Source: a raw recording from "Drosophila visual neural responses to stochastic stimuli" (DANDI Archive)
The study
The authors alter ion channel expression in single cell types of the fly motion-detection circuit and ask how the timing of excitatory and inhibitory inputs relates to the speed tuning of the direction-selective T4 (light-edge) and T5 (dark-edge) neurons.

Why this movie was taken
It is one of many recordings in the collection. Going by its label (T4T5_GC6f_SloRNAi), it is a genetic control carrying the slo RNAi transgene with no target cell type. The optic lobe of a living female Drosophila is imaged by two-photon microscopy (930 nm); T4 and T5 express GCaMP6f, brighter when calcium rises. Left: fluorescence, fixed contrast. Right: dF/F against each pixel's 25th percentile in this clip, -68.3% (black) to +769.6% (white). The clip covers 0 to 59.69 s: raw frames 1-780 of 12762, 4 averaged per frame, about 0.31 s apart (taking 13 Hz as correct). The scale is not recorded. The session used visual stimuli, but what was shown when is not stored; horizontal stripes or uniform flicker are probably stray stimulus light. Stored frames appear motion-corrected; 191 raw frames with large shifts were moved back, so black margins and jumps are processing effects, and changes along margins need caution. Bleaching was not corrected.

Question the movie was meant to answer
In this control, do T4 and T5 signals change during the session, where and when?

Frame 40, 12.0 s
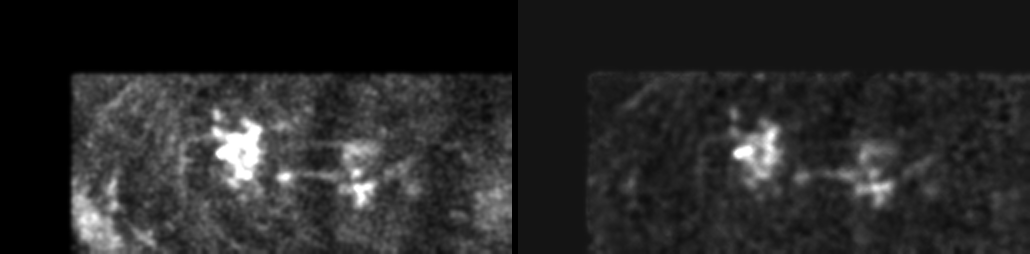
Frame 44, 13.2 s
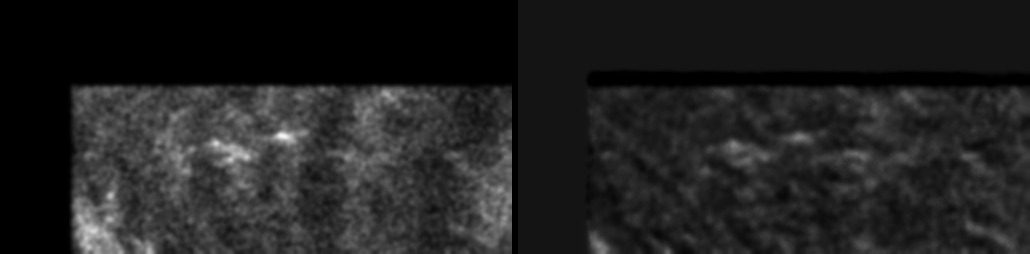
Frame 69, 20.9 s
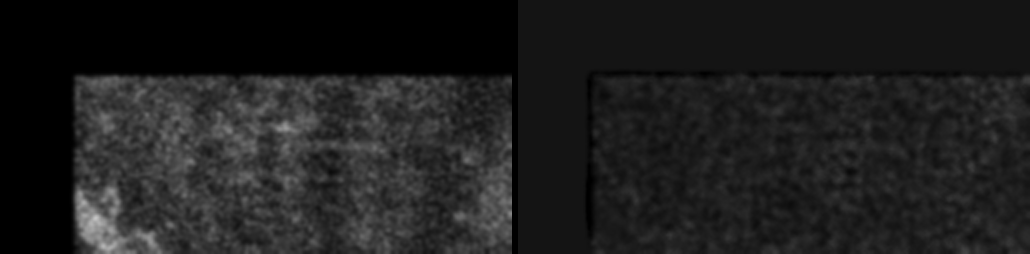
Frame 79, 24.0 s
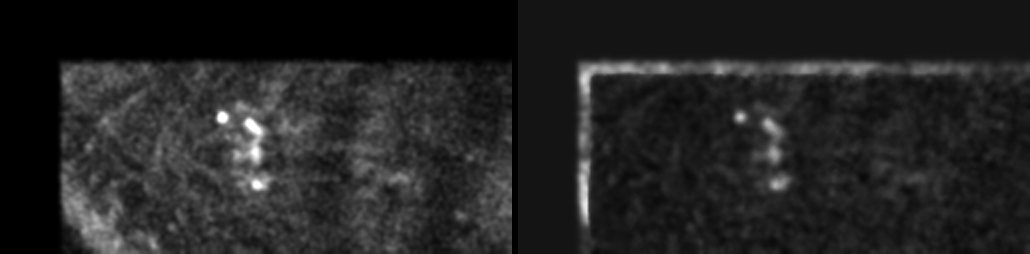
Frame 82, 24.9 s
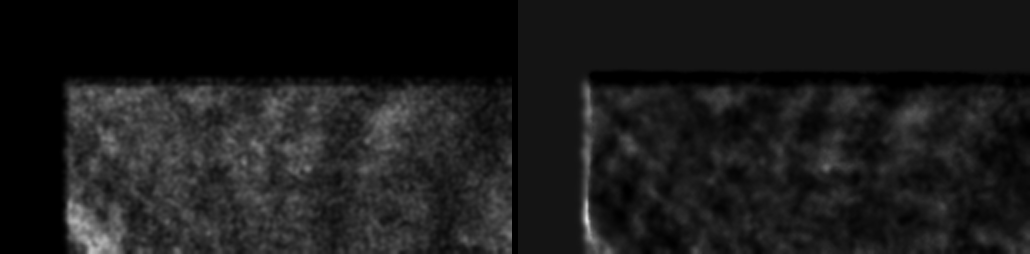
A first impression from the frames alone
The far-side partner trails the main cluster in both travel directions, so a tilt of the columns may not explain the lag. Seen: in the upward wave at 12.0 s the brightest far-side part lies lower than the main cluster, so it trails. In the downward wave the far patch is higher at 33.8 s and again at 34.8 s, so it also trails, although the two are nearly level at 34.2 s. The far side is also last to respond in the 23.7-25.2 s event, and the strong partner appears after the hooked neurite in the 45.8-47.4 s event. Inference: a fixed tilt should reverse the order when travel reverses. A persistent lag points to a real delay or slower calcium signal in one compartment, or to different cells with offset receptive fields. A few tenths of a second is too long for simple conduction along such a short axon. Because the main cluster changes depth with direction, a more complex geometry remains possible.

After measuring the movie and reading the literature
Far-side lag changes with direction; mostly slant
In this fly's motion-vision centre, activity on one side of a dark band trails the other side when it sweeps one way but not clearly when it sweeps back, and in a second fly the order fully reverses, so a slanted map explains most of the lag while a small leftover of about a tenth of a second in this fly stays unexplained.

The test this finding needs is to split the lag into a part that flips with travel direction (a slanted map) and a part that does not (a delay). In the target movie that test came out mixed, so I state that first. Over 12 overlapping pairings of main-side bands and waves, the common delay excludes zero in 8 and the slant in 6; for pooled bands and light edges, delay is +0.33 frames [0.14,0.51], about 0.1 s, and slant +0.50 [0.32,0.67]. A known one-frame delay added to the far side was recovered.

T4 and T5 terminals map visual space in the lobula plate, so a moving edge makes a travelling band of calcium. Stray screen light in two sister recordings rises and falls in the windows where the waves occur here. I infer light and dark edges, first one way, then the other.

The first reader said that the far side trails in both directions. Seen: in 2 of 2 upward waves it trails (pooled +0.83 and +1.52 frames). In 2 of 2 downward waves it does not measurably trail against the pooled or brightest main band (-0.17 and +0.17 pooled; +0.11 and -0.05 against the inner band). Against the outer band it leads by 0.69 in the light wave but trails by 1.46 in the dark one, on three dim blocks.

Part of the confusion is a change of reference: the outer main band dominates going up and the inner one going down. Other flies favour slant. In rec_15983413 the far side trails in 3 upward waves and leads in the one downward wave that could be measured; slant excludes zero in 8 of 9 pairings, delay in 1 of 9. In rec_15983353 the order reverses with direction in all 4 pairings, though it lacks a clear dark band and a delay remains in the two pairings with the dark downward wave. rec_15982172 was inconclusive.

I conclude that slant and layer switching are the main cause (65%), with a residual whose cause is untested. It could be a layer or dark-edge delay, offset receptive fields, or processing: the clip averages four frames to 0.31 s, 191 raw frames were shifted, frames 109-111 are blurred, and there are only four complete waves. Edge speed barely varies, so lag against speed could not be tested.

The far side is probably also lobula plate: cell-body-like blobs lie beyond it in other flies, it responds to light edges, and cell-body fibres are known to cross this neuropil. The partners are then different cells; this is inferred.

The source paper could not be opened. The nearest paper opened, PMC8769539, maps T4/T5 tuning retinotopically but gives no cross-band timing in the passages read.

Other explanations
1. Real direction-independent delay added to tilt, in a layer, compartment or for dark edges: about 20%. For: common part above zero in 8 of 12 pairings here and 2 of 4 in rec_15983353, larger with dark edges. Against: 1 of 9 in rec_15983413; +0.12 [-0.11,0.34] for A in the light pair; the largest values rest on few or dim blocks.
2. A pure delay with no tilt: about 3%. Against: order reverses in two other flies and for A in the light pair here.
3. Different layers with offset receptive fields or tuning, sampled unequally by direction: about 50% as the source of the residual. For: A/B dominance switches.
4. Far side is lobula T5 dendrites: about 15%. For: responds in both directions (489, 522). Against: strong response to light edges.
5. Motion, focus change, scatter, averaging: about 20% as contributor to the residual. Frames 109-111 are blurred; 191 raw frames were shifted.

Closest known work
Nearest: PMC8769539 (passages opened). Same: GCaMP6f in T4/T5 terminals, ON and OFF edges, retinotopic tuning maps in the lobula plate. Differs: maps tuning and receptive-field position, not timing across a dark band. Left as new: only the measured cross-band lag and its change with direction in these clips.
PMC5582866 (passages opened): retinotopic columns, four direction layers, T4 light and T5 dark; no cross-layer lag in the passages.
PMC6797552 (passages opened): T4/T5 cell-body fibres penetrate the lobula plate; anatomy only.
PMC5047565 (passages opened): T4/T5 terminals on the transverse plane, gratings; no wave timing.
PMC12724164 (passages opened): retinotopy and arbours; no timing.
No paper on this lag was found.

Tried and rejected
Kymographs without per-frame background subtraction: misled by the bright screen. Darkest-pixel trace of the main movie: spoiled by moving margins, so stimulus timing came from rec_15982171 and rec_15982172. Deeper far band x388-432: early rise at 108-109 coincides with shifted frames. Event at 59 s: clip ends too early. rec_15983413 dark downward wave: too few blocks. rec_15982172: fits inconclusive. Lag against edge speed and raw 13 Hz cross-correlation: cannot be run here. Within the main side, B trails A upward only at y145-175; over the full depth the median is about 0, so not used as proof of tilt. My first report took the common delay as 30-40 ms from A alone; a check shows that this was selective. First guess that the far side is lobula: dropped.

